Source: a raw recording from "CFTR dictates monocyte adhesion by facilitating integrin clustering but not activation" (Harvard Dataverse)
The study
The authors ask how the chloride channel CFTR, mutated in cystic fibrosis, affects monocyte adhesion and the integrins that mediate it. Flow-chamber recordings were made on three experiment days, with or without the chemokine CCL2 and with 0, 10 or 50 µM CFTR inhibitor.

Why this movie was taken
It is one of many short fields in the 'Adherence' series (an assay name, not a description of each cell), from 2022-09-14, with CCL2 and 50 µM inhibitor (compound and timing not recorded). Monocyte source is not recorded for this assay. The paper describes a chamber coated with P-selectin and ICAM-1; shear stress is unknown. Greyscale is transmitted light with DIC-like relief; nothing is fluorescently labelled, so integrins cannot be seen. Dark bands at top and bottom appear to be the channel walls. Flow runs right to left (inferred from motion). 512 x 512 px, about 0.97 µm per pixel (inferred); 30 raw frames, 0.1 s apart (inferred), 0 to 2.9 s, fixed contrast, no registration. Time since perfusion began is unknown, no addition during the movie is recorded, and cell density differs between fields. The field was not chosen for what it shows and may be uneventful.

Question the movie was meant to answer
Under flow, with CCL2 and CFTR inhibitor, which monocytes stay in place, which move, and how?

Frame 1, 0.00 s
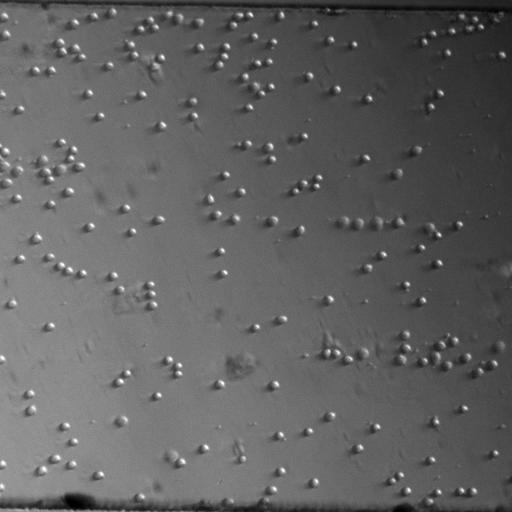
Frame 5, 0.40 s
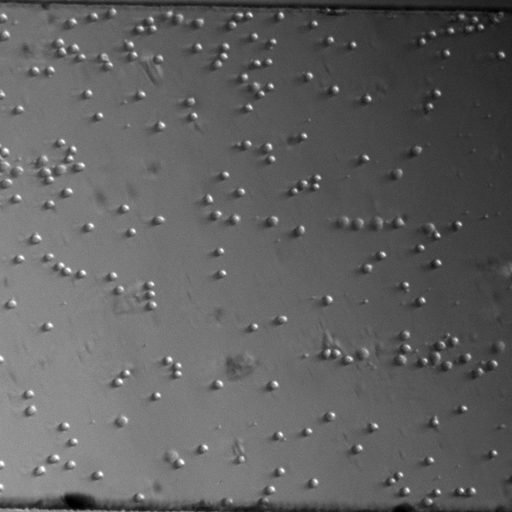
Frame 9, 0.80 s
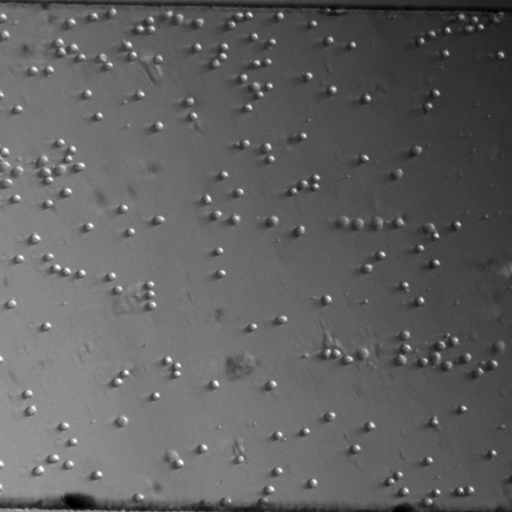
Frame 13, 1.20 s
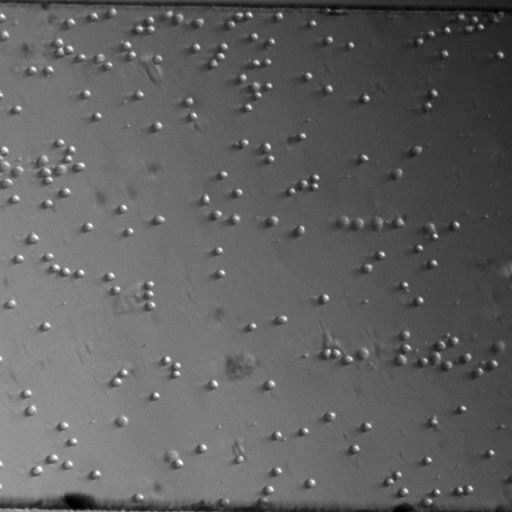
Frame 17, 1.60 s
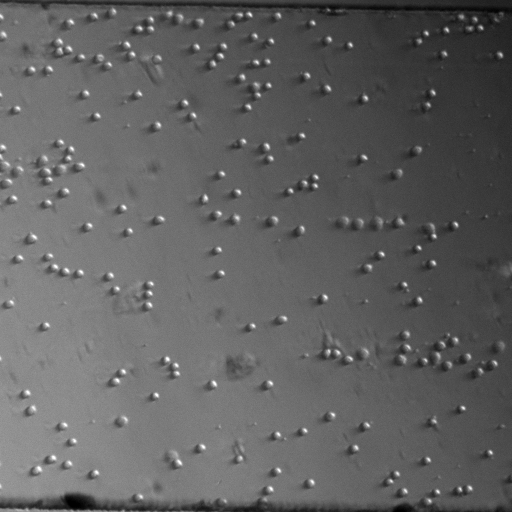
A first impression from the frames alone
Holding cells of several shapes share one narrow flow line about 300 µm long. Frames: the pale row, a rough-outlined cell, a compact cell beside it and a lone oval cell much further downstream lie at nearly the same height and barely move in 2.9 s. Round cells roughly 15-45 µm to the side of this line creep about 8-10 µm. The grouping is not perfect: a cell near the upstream end of the line creeps several µm. Inference: mutual shelter poorly explains the isolated oval cell. A coating stripe could, or a narrow plume of activating or damage signal carried downstream from an upstream cell. The mixed shapes could be a response to that signal or different stages of spreading.

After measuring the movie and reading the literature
With CCL2, stopped monocytes share flow-aligned lanes
In a flow chamber with the chemokine CCL2, 30 of the 39 stopped monocytes in one field lie in narrow lanes along the flow while only 10 of 105 creeping cells do; the cause was not tested, and an unevenly coated floor is the likeliest guess.

What cannot be settled comes first: the floor is unlabelled, no lane is seen forming, and no blocker or reversed flow exists, so no cause is tested. All movies are from one day, and the two fields without CCL2 hold too few cells (4 of 299, 2 of 219) to ask whether holders form lanes there.

Monocytes rolling on P-selectin normally creep until a chemokine makes their integrins hold. In this field most cells creep a few micrometres in 2.9 s. The first reader's line of holders is real: nine tracked cells over 240 px moved 0.0-0.2 px, a tenth looks fixed by eye, and seven of nine cells 25-46 px aside creep. No label shuffle in 5,000 gave so rich a strip. Neighbouring creepers move 2.5-10.5 µm, and the line spans 230-265 µm.

The line belongs to a wider pattern. In the main field 30 of 39 holders, but 10 of 105 creepers, lie in lanes; shuffling gives 7.8 and 22.1. A holder's neighbour along the flow holds with probability 0.80 against 0.26, across the flow at chance. Fields 3 and 7, also CCL2 with inhibitor, repeat it (22 of 28, 40 of 45). Field 4, CCL2 without inhibitor, is mixed: cells crowd into bands, but nearly all hold, and the lane test gives p = 0.062 while the pair test gives p = 0.0003.

My best guess, at about 50%, is a floor unevenly coated with the factor that turns creeping into holding, simplest bound CCL2. It fits several lanes per field, reach beyond 120 px, and an axis near the wall rather than the slightly oblique creep. Against it, the main line starts inside the field, lane positions in the main field match no other field, no floor texture is visible, and some creepers sit in lanes. Creep speed without CCL2 shows no stripes, but that test would miss a 25% slowing.

A downstream plume, the reader's other idea, remains possible, as does lane building by capture and shelter: short-range correlation is strongest, and creepers near holders are slower in field 7, though not significantly in main and not in field 3. Uneven feeding could explain field 4. Pale row cells are larger, which fits spreading but does not prove it.

The source paper could not be read; its record has no lanes. The nearest opened paper shows fast local adhesion to bound CCL2, without flow or lanes. What remains is a descriptive pattern: if it holds, adherent counts per field would depend partly on how many lanes each field contains, which was not tested.

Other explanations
1. Cell-derived plume (ATP, lipid mediator, damage signal) carried downstream: about 15%. For: main line begins in the field; alignment with bulk flow; a 10 µm plume is possible at an assumed 100/s. Against: several lanes per CCL2 field; no clear downstream widening (residual sd downstream/upstream 2.3/3.7, 8.3/10.1, 12.8/9.3, 14.3/13.6 px), though lane width was not tested formally; no source seen.

2. Self-built lanes by secondary capture, collision or shelter: about 15%. For: correlation is highest at short range (field 3: 0.74 at 25-60 px, 0.46 at 60-120, 0.26 at 120-250); crowded bands in field 4; creepers sharing a streamline with holders are slower in field 7 (5.3 against 9.7 px, p 0.013). Against: that slowing is not significant in main (4.3 against 6.4, n = 9, p 0.53), absent in field 3 (7.7 against 7.6, p 0.42) and untestable in field 4 (n = 5 against 3, p 0.27); reach beyond 120 px in main and field 7. The lack of lanes without CCL2 does not count, since almost nothing holds there.

3. Uneven feed or earlier arrival in certain streams: about 10%. Creepers lie between lanes in main, 3 and 7, which disfavours it; field 4 has few cells between bands, which favours it.

4. Different cell type, dead or pre-spread cells: about 5%. Holder contrast equals mover contrast in main (median 1.78, 1.77), and is lower in the other three CCL2 fields (1.70/2.14, 2.09/2.27, 1.80/2.00), so a cell difference or spreading after arrest is possible.

5. Other causes, such as a local shear difference: about 5%.

6. Drift, tracking, chance: excluded for main.

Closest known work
Nearest opened: PMC3656870: CCL2 co-immobilised with VCAM-1 raises THP-1 adhesion within 100 ms. Same: surface-bound CCL2 acts locally and fast. Differs: AFM, VCAM-1, no flow, no lanes. Left as new here: only the description that holders in CCL2 fields fall in flow-aligned lanes.
PMC3392659 (opened): review of chemokine and selectin cues for place and time of leukocyte arrest. Differs: neutrophil focus; no stripes in passages read.
PMC13685610 (opened): same group, chemokine-induced adhesion; no spatial pattern in passages read.
PMC5663538 (not opened, abstract): rolling persistence on selectins; no lanes in abstract.
Leukocyte strings by secondary capture are recalled as known; no primary paper was found, so this is a lead only.

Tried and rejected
Rejected: drift and splices; chance alignment in main; dependence on holder threshold or debris cut; shelter as the only cause in main and field 7.
Not decided: P-selectin stripes (strong ones unlikely in no-CCL2 channels only); one stripe shared by fields (2 of 6 pairs); lanes without CCL2 (too few holders); field 4 lanes of holders as distinct from bands of cells (p 0.062 and 0.0003).
Circular and not used as proof: movers within 8 px of band centre lines, 1 in total, because bands were chosen for their holders.
Processing: tracks and counts use every raw frame, no projection; mean and standard-deviation images only served to look for floor texture. Flattening and wall-tilt correction cannot make cells hold. The 2.9 s excerpt can make slow or pausing cells look like holders, so 'hold' means hold for 2.9 s.

